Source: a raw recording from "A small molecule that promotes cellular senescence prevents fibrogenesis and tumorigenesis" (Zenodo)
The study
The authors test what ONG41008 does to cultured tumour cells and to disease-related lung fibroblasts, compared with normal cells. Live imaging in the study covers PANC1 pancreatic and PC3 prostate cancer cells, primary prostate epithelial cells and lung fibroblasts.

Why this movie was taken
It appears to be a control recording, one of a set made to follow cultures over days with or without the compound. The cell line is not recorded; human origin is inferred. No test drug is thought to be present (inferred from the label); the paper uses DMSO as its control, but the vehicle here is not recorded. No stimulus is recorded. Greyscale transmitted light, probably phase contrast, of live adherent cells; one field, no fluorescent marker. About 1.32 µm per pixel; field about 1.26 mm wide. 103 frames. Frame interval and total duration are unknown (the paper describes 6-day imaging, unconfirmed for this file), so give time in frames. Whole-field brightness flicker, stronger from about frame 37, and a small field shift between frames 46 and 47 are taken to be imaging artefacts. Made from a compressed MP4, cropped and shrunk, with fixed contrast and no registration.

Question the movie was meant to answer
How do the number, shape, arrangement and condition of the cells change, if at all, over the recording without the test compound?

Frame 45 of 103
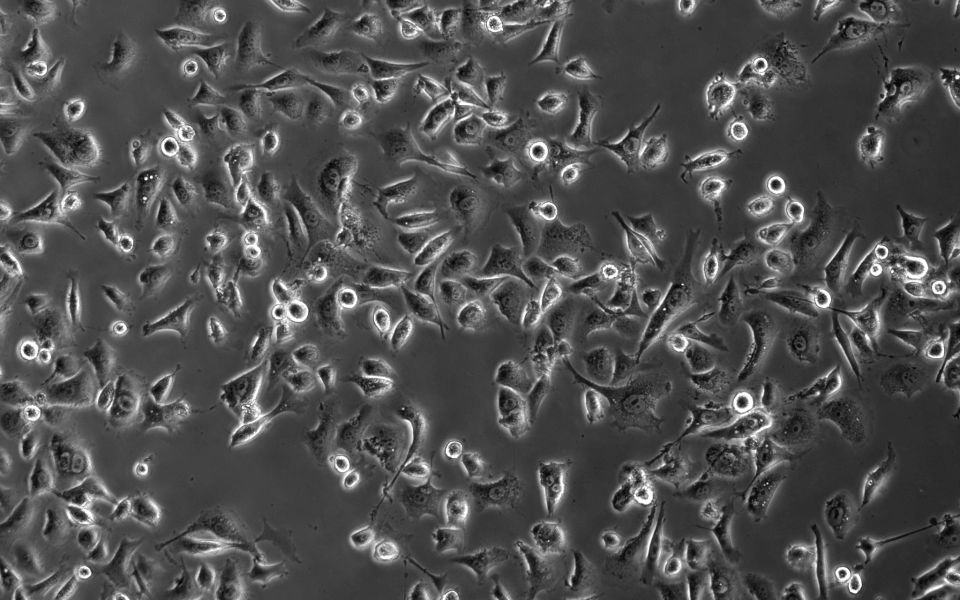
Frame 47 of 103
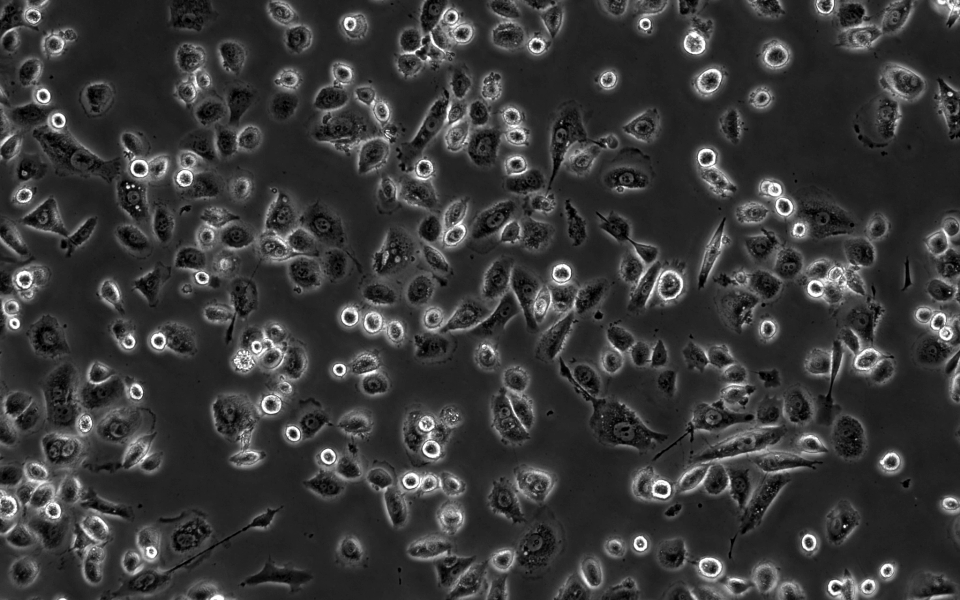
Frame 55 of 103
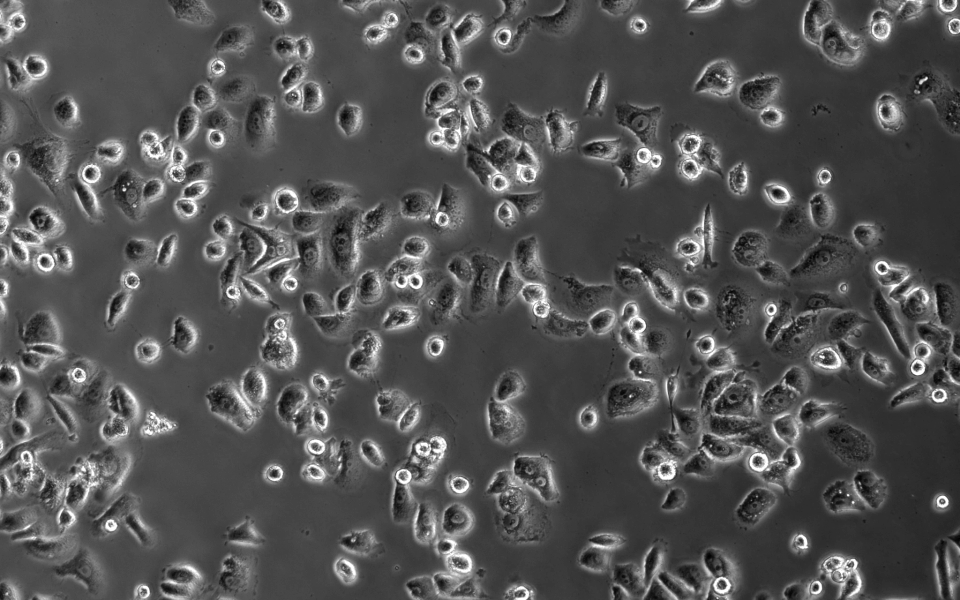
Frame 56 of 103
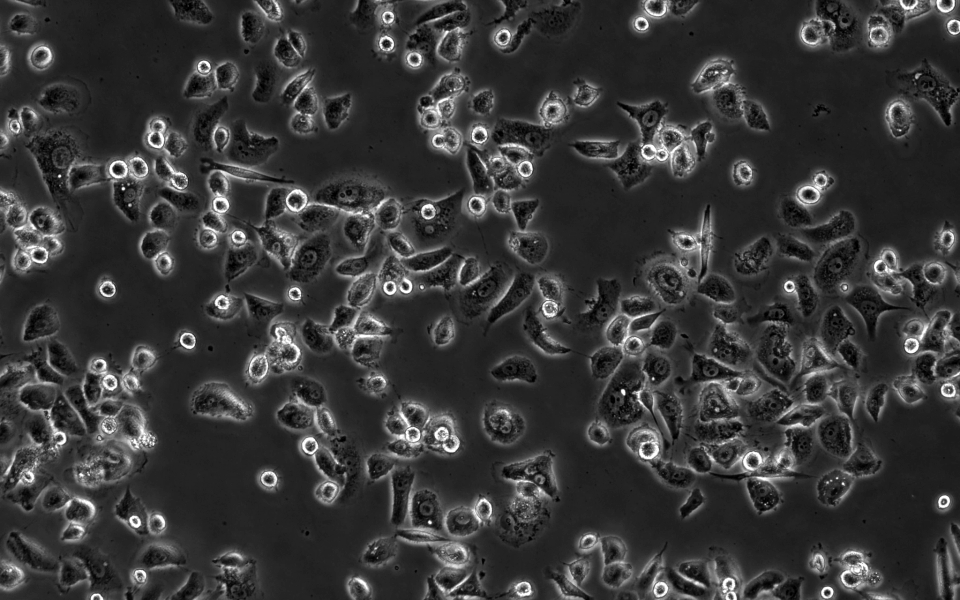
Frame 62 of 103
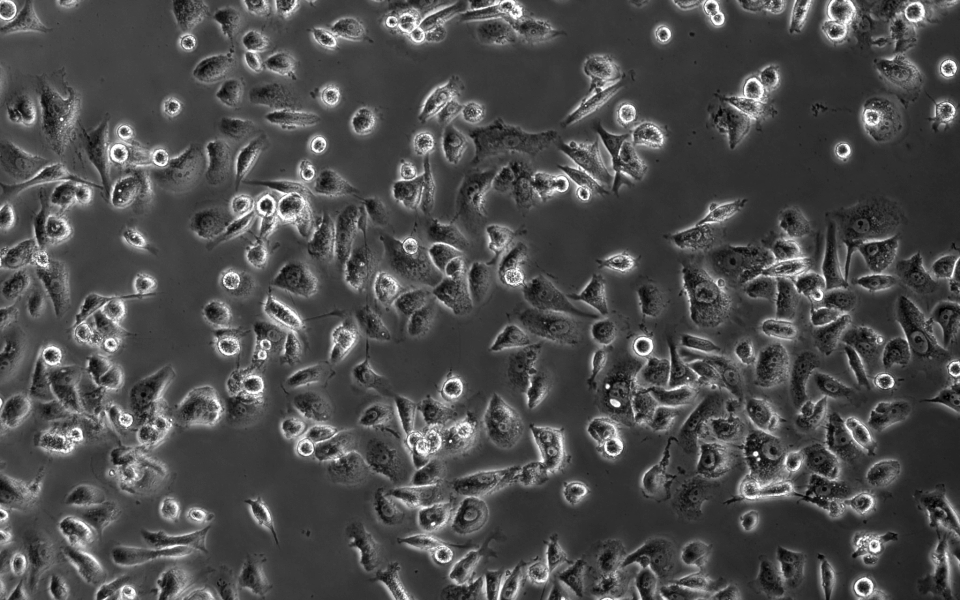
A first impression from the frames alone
Population-wide, reversible rounding and slowing in an unstimulated control. Seen: spindle and stellate cells at frame 46 are mostly compact ovals or haloed balls at frame 47. By the notes' estimates, coverage goes from 51% to 45% and then 41% by frames 51-52, and movement drops from about 20 to 7-8 µm per frame. Elongated shapes return by about frame 62. The cells otherwise reshape one by one, so a shared trigger is likely, and recovery shows that most stayed viable. Inference: cooling, medium exchange or a pause in recording transiently weakened adhesion or protrusion; the field shift in the same step supports handling. If so, this 'control' contains an unrecorded perturbation that would confound shape, motility and coverage comparisons.

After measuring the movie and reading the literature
Control cells pulled in when the dish moved
Midway through this untreated recording about half of the cells that could be followed pulled in their arms within one frame, in the same step as the dish shifted, and then spread again, probably because the dish had been handled.

Untested first: no timestamps, environmental logs, sister wells or adhesion markers exist here, so the cause of this event cannot be tested. There is one event in one film.

What is seen is a one-sided change of shape. Cells in this culture normally extend and withdraw arms individually: from frame 45 to 46, in three crops, 11 of 28 hand-matched cells became longer, 3 more compact and 14 kept their shape. From 46 to 47, across five crops, none of 37 was seen to lengthen, 19 became compact and 18 kept their shape. The scoring was by eye and unblinded. The reader's 'population-wide' is therefore too wide: about half of the cells I could match responded, while several large granular and long bipolar cells did not.

Whole-field measures agree in direction. Orientation coherence fell from 0.46 to 0.38, the film's largest one-frame change, and coverage from 53% to 48% and then 44%. Tiles fell in 21 of 24 places, though ordinary moments reach 19, and one strip in the right half held out. Cells also slowed, from about 22 to 13.5 µm per frame; the reader's 7-8 µm was not reproduced. Haloed balls accumulated over several frames rather than at once, and total bright area did not step.

Compression, cropping and the lack of registration did not create this: blur, contrast and shift do not reproduce it and cells are recognisable across the step. Omitted frames or a changed interval remain possible and could exaggerate both its suddenness and the slowing.

The static background moved by about 12 µm in the same step and stayed moved. I infer that the dish was disturbed or handled, and that this made cells retract. Fresh serum is plausible, since its lysophosphatidic acid is consumed by pancreatic cancer cells and rounds PC-3 cells within minutes; cooling or CO2 loss is nearly as likely. No sign of new medium was found. The film's opening is also compact and slow, which may be recovery from mounting but may equally be normal spreading after seeding.

'Reversible' is half right. Coverage and movement return by about frame 60. Elongation does not: even at equal coverage coherence stays at 0.41 rather than 0.46.

The source passages I read mention no interruption. The nearest known result is LPA-induced rounding of PC-3 cells (PMC10964937). What remains new is only that this control film contains such an event, so shape and motility should not be compared across frame 47 without knowing what was done.

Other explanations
1. Cooling or pH change during a pause, no new medium (about 35%). For: plate offset, slowing with compaction. Against: slow, incomplete recovery, though the clock is unknown. PMC3720612 used 5 days at 25 °C and does not test this.
2. Frames cut out, or the interval changed, at the restart, as the main cause of the slowing (about 10%). For: frames correlate better after 47. Against: correlation decays gradually, and coverage growth per frame is similar (0.0059-0.0082 in 12-40, 0.0072 in 51-66; but 0.0018 in 1-12 and 0.0022 in 66-90, so this clock is weak). It cannot explain the compaction.
3. Focus, contrast or flicker artefact (under 2%). Sharpness unchanged; imposed blur, sharpening, gain and offset do not lower coherence to 0.38.
4. Splice to another well (under 2%). Cells identifiable; registered 46-47 correlation 0.26 v 0.035-0.066 for distant frames.
5. Event arising within the culture, e.g. a paracrine wave or synchronous mitosis (about 5%). Against: coincides with the plate shift; many cells are flat nucleated ovals.
6. Unrecorded addition of vehicle, drug or enzyme (about 5%). Not excluded.

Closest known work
Nearest: PMC10964937 (opened, passages): states that LPA rounds PC-3 cells within 7 min with or without serum, then increases adhesion at 2 h. Same: fast rounding, later re-adhesion, in a line the study used. Differs: deliberate ligand; our line and trigger are unknown.
PMC6863394 (opened, passages): pancreatic cancer cells consume serum LPA and raise traction through LPAR1/RhoA on serum stimulation. Differs: no refeed rounding.
PMC3720612 (opened, passages): WI26 fibroblasts altered by 5 days at 25 °C, some rounded after rewarming. Differs: long cold, no recovery at 24 h.
PMC10313884 (opened, passages): multi-day time-lapse of cancer cells; passages retrieved report no refeed rounding.
PMC5739775 (not opened; abstract opening): ephrin A1 signalling, transient rounding.
Left as new: only that this particular control film contains such an event. Searches 16, 21, 22, 25, 26 found no paper describing one in a control time-lapse.

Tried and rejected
Isolated-cell segmentation (a check crashed; a check found only 5-12 isolated cells per frame around the step). Third-by-third circularity: p=0.37, 0.02 and 0.48 uncorrected, so no support beyond the middle third; not used.
Bright-pixel area: no step, against a sudden rise in haloed cells.
My registered crops in checks moved frame 46 the wrong way (correlation 0.07 with that shift, 0.25 with the right one). Cells were matched by eye across the remaining offset of about 14 by 9 px; the measurements do not use that shift, except a coherence control where direction is irrelevant.
My earlier wording that most cells compacted and that the right third did not respond was withdrawn: 19 of 37 cells, and only x=640-800 resisted. My earlier suggestion that crowding explains the poor recovery of elongation is not supported at matched coverage.

